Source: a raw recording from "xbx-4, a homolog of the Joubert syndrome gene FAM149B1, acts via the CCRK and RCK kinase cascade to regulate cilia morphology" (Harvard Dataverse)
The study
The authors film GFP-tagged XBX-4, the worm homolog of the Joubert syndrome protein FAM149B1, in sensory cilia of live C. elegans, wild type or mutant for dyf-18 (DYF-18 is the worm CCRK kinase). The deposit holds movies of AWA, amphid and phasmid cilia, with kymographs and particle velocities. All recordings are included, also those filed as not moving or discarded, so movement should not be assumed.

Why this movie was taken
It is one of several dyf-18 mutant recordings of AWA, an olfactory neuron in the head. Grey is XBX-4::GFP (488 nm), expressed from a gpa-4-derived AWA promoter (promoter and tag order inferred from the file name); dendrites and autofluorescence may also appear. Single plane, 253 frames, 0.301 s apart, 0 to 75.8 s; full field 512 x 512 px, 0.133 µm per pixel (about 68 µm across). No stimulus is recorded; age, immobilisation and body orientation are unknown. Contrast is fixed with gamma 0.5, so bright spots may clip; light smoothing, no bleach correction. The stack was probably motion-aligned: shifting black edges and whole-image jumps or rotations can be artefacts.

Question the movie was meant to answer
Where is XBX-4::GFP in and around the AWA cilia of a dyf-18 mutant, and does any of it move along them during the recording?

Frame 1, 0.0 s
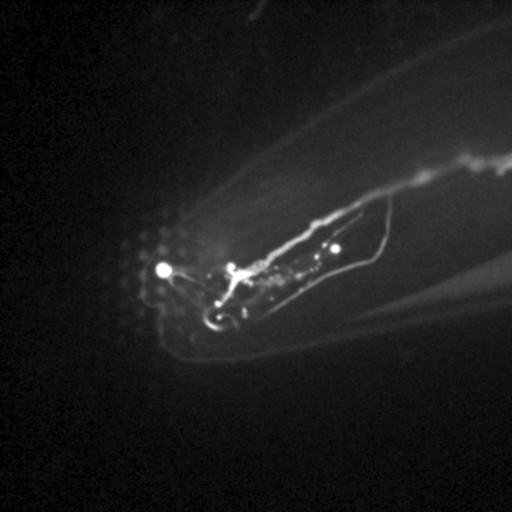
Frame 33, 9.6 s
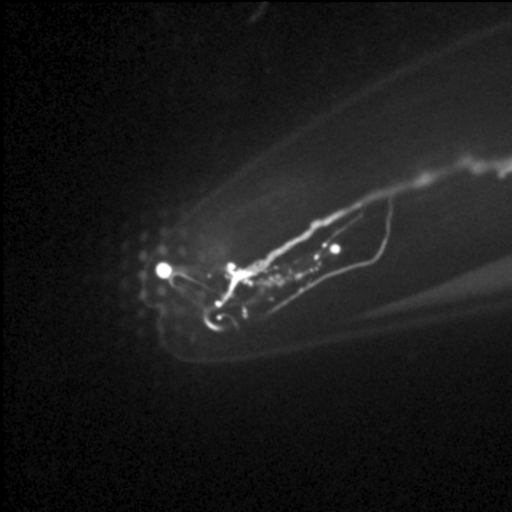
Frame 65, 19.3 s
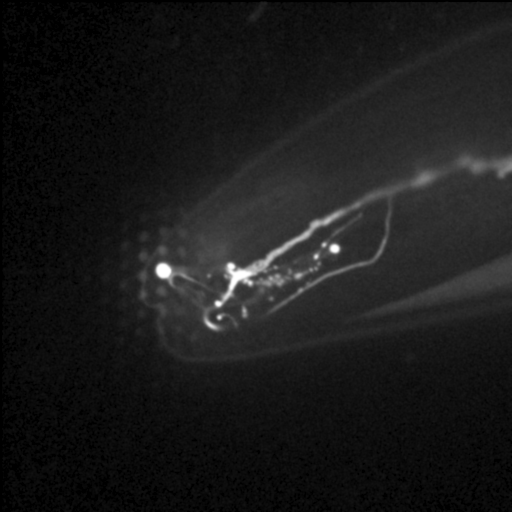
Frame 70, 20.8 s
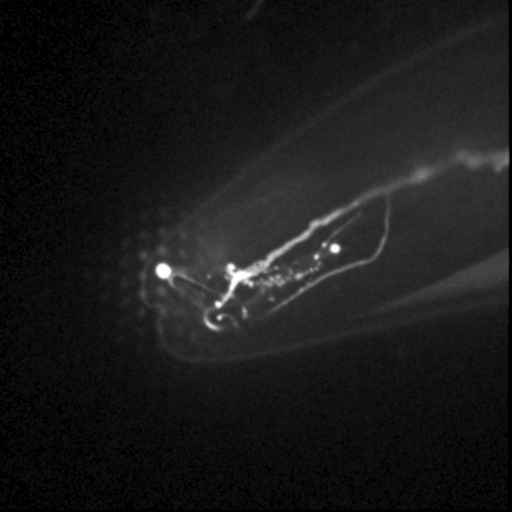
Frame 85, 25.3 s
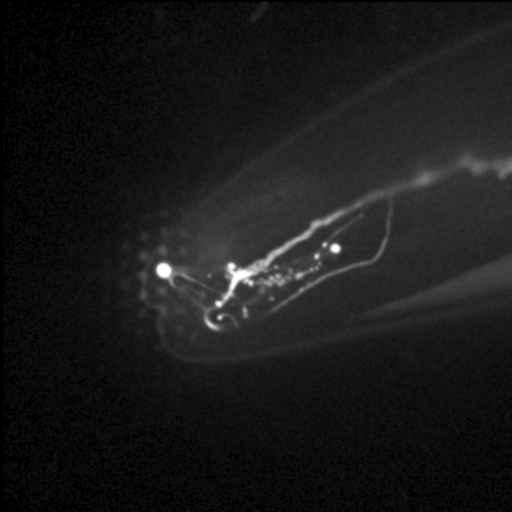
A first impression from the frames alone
A roughly 25 µm process meets the dendrite far behind the ciliary base and runs toward the nose: overgrown backward cilium or ectopic dendritic branch. Seen: a smooth process of even thickness meets the dendrite about 23 µm behind the base in every frame, including during head swings. It bends sharply and runs forward beside the dendrite, then fades about 3 µm from the looped branch. The free end stays about as far from that branch when the hook is sharpest near the end, so refocusing alone does not reveal a bridge. Known: DYF-18 limits cilium length, and AWA normally has one unbranched dendrite. Inference: a cilium should trace back to the base, yet the visible attachment is at the dendrite. This favours an ectopic dendritic branch carrying XBX-4, or a cilium linked to the ending out of plane whose tip lies against its own dendrite. The two readings have opposite polarity, and a branch would make the absence of trains there uninformative about IFT.

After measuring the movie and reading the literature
A long hooked process meets its own dendrite
In 1 of 3 worms lacking the kinase DYF-18, a thin hooked process about 25 µm long lies beside the AWA smell neuron's dendrite and appears to meet it about 22 µm behind the cilium base; whether it is an overgrown cilium that turned backward or an extra branch of the dendrite cannot be settled from one focal plane.

AWA normally has one unbranched dendrite ending in a tree-like cilium (established knowledge). In this dyf-18 mutant a thin hooked process lies beside the dendrite throughout the movie. It is about 25 µm long and 0.5-0.6 µm wide, near the resolution limit, and in the image it meets the dendrite 22 µm behind the cilium base. The first reader saw this correctly, except that only the width is even. Brightness drops two-fold about 6 µm from the dendrite and keeps falling, partly through focus. The front end also fades, 2-3 µm short of the looped branch, and no bridge could be revealed.

It is one animal: 1 of 3 dyf-18 worms and 0 of 1 wild-type worm. The second movie showing it, dyf-18_030, is the same worm.

What is seen is the process and its meeting with the dendrite in projection. What is untested is whether they join, where the process starts, and whether loss of DYF-18 caused it. The tests that would decide, a z-stack and axoneme or transition-zone markers, do not exist here, and overlap in a single plane could produce the apparent join.

I tried two substitutes. Transport would give polarity, but nothing moves along the hook, in a test that recovers artificial trains of 15% of local brightness and barely those of 8%. Focus change gives a rough depth. When the focus shifts, the hook's last 2 µm blurs less than the dendrite on either side (squared-width change 0.21-0.25 against 0.60 and 1.09 µm²), in a measurement that passed a control with known blur. Against that, the hook's end dims as much as the dendrite (3.5-4.0-fold against 2.9-3.1-fold), and its blur rises as it approaches. The two may be close together or joined.

The best guide is another mutant worm. In dyf-18_006 a cilium that begins at the fork curls round and runs 14-16 µm backward with similar width, dimming on the way, though not steadily. Wild-type cilia also have shorter backward twigs, and DYF-18 loss is known to lengthen cilia. I lean to an overgrown cilium that turned backward (about 55%). A dendritic branch is a serious rival (about 33%), and a process of the other AWA or another cell is less likely (about 12%).

The source paper could not be opened. The nearest paper opened, PMC9391949, marks AWA dendritic branches in a caption. Two others describe branches from the periciliary compartment in IFT and tub-1 mutants. What is left as new is a single process meeting the dendrite far behind the base, in one worm.

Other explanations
Ectopic dendritic branch arising about 22 µm behind the base and turning forward (about 33%). For: continuous with the dendrite in projection; branch-like 70 degree angle; similar peak dimming with defocus at hook end and dendrite; hook blur rises steadily toward the dendrite, so it approaches the dendrite's depth; AWA 'dendritic branches' are marked in a related paper (caption only). Against: blur of the hook end stays well below the dendrite's; the process is dimmest next to its supposed parent; branches in the papers opened arise from the periciliary compartment, not the shaft.
Process of the other AWA neuron or another labelled cell crossing in projection (about 12%). For: single plane, some structures at the nose unassigned. Against: the hook is largely in focus with the imaged ending. Relative motion in head swings (sd about 0.4 px, about 1 px in swings) does not discriminate.
Imaging artefact: excluded for the existence of the process, not for the join, which a single-plane projection could produce.

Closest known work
Nearest opened: PMC9391949 (opened). Same lab and AWA promoter; the Fig. 1C caption marks 'dendritic branches', and the text says dyf-18 loss elongates cilia. Differs: membrane GFP, dyf-5(XS)/cdkl-1 backgrounds, figure not viewed, no hook meeting the dendrite described.
PMC11593760 (opened in passages): AWA branches from the periciliary compartment in IFT mutants, with microtubules and some ciliary proteins. Differs: origin at the base, IFT mutants.
PMC6624019 (opened in passages): AWA periciliary branches in tub-1 mutants. Differs: gene and origin.
PMC13126320 (opened in passages): xbx-4 affects AWA cilium shape; no such branches in the passages read.
PMC13732483 (not opened; abstract opening): cilium-cilium contacts, not cilium-dendrite.
PMC6482063 (from memory): not available.
Left as new: one animal's 25 µm process meeting the shaft about 22 µm behind the base.

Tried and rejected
Transport as a polarity readout: nothing above about 15% of local brightness, while injected trains were recovered (earlier script versions failed). It cannot exclude fainter trains. A hidden bridge at the front end: none in four blocks. Defocus as a depth gauge: width and peak dimming disagree; real defocus is not Gaussian and the dendrite is thick. Relative motion in head swings: not discriminating. Mid-hook brighter than the dendrite: dropped as evidence because the dendrite is out of focus there. dyf-18_030 as a replicate: same worm.

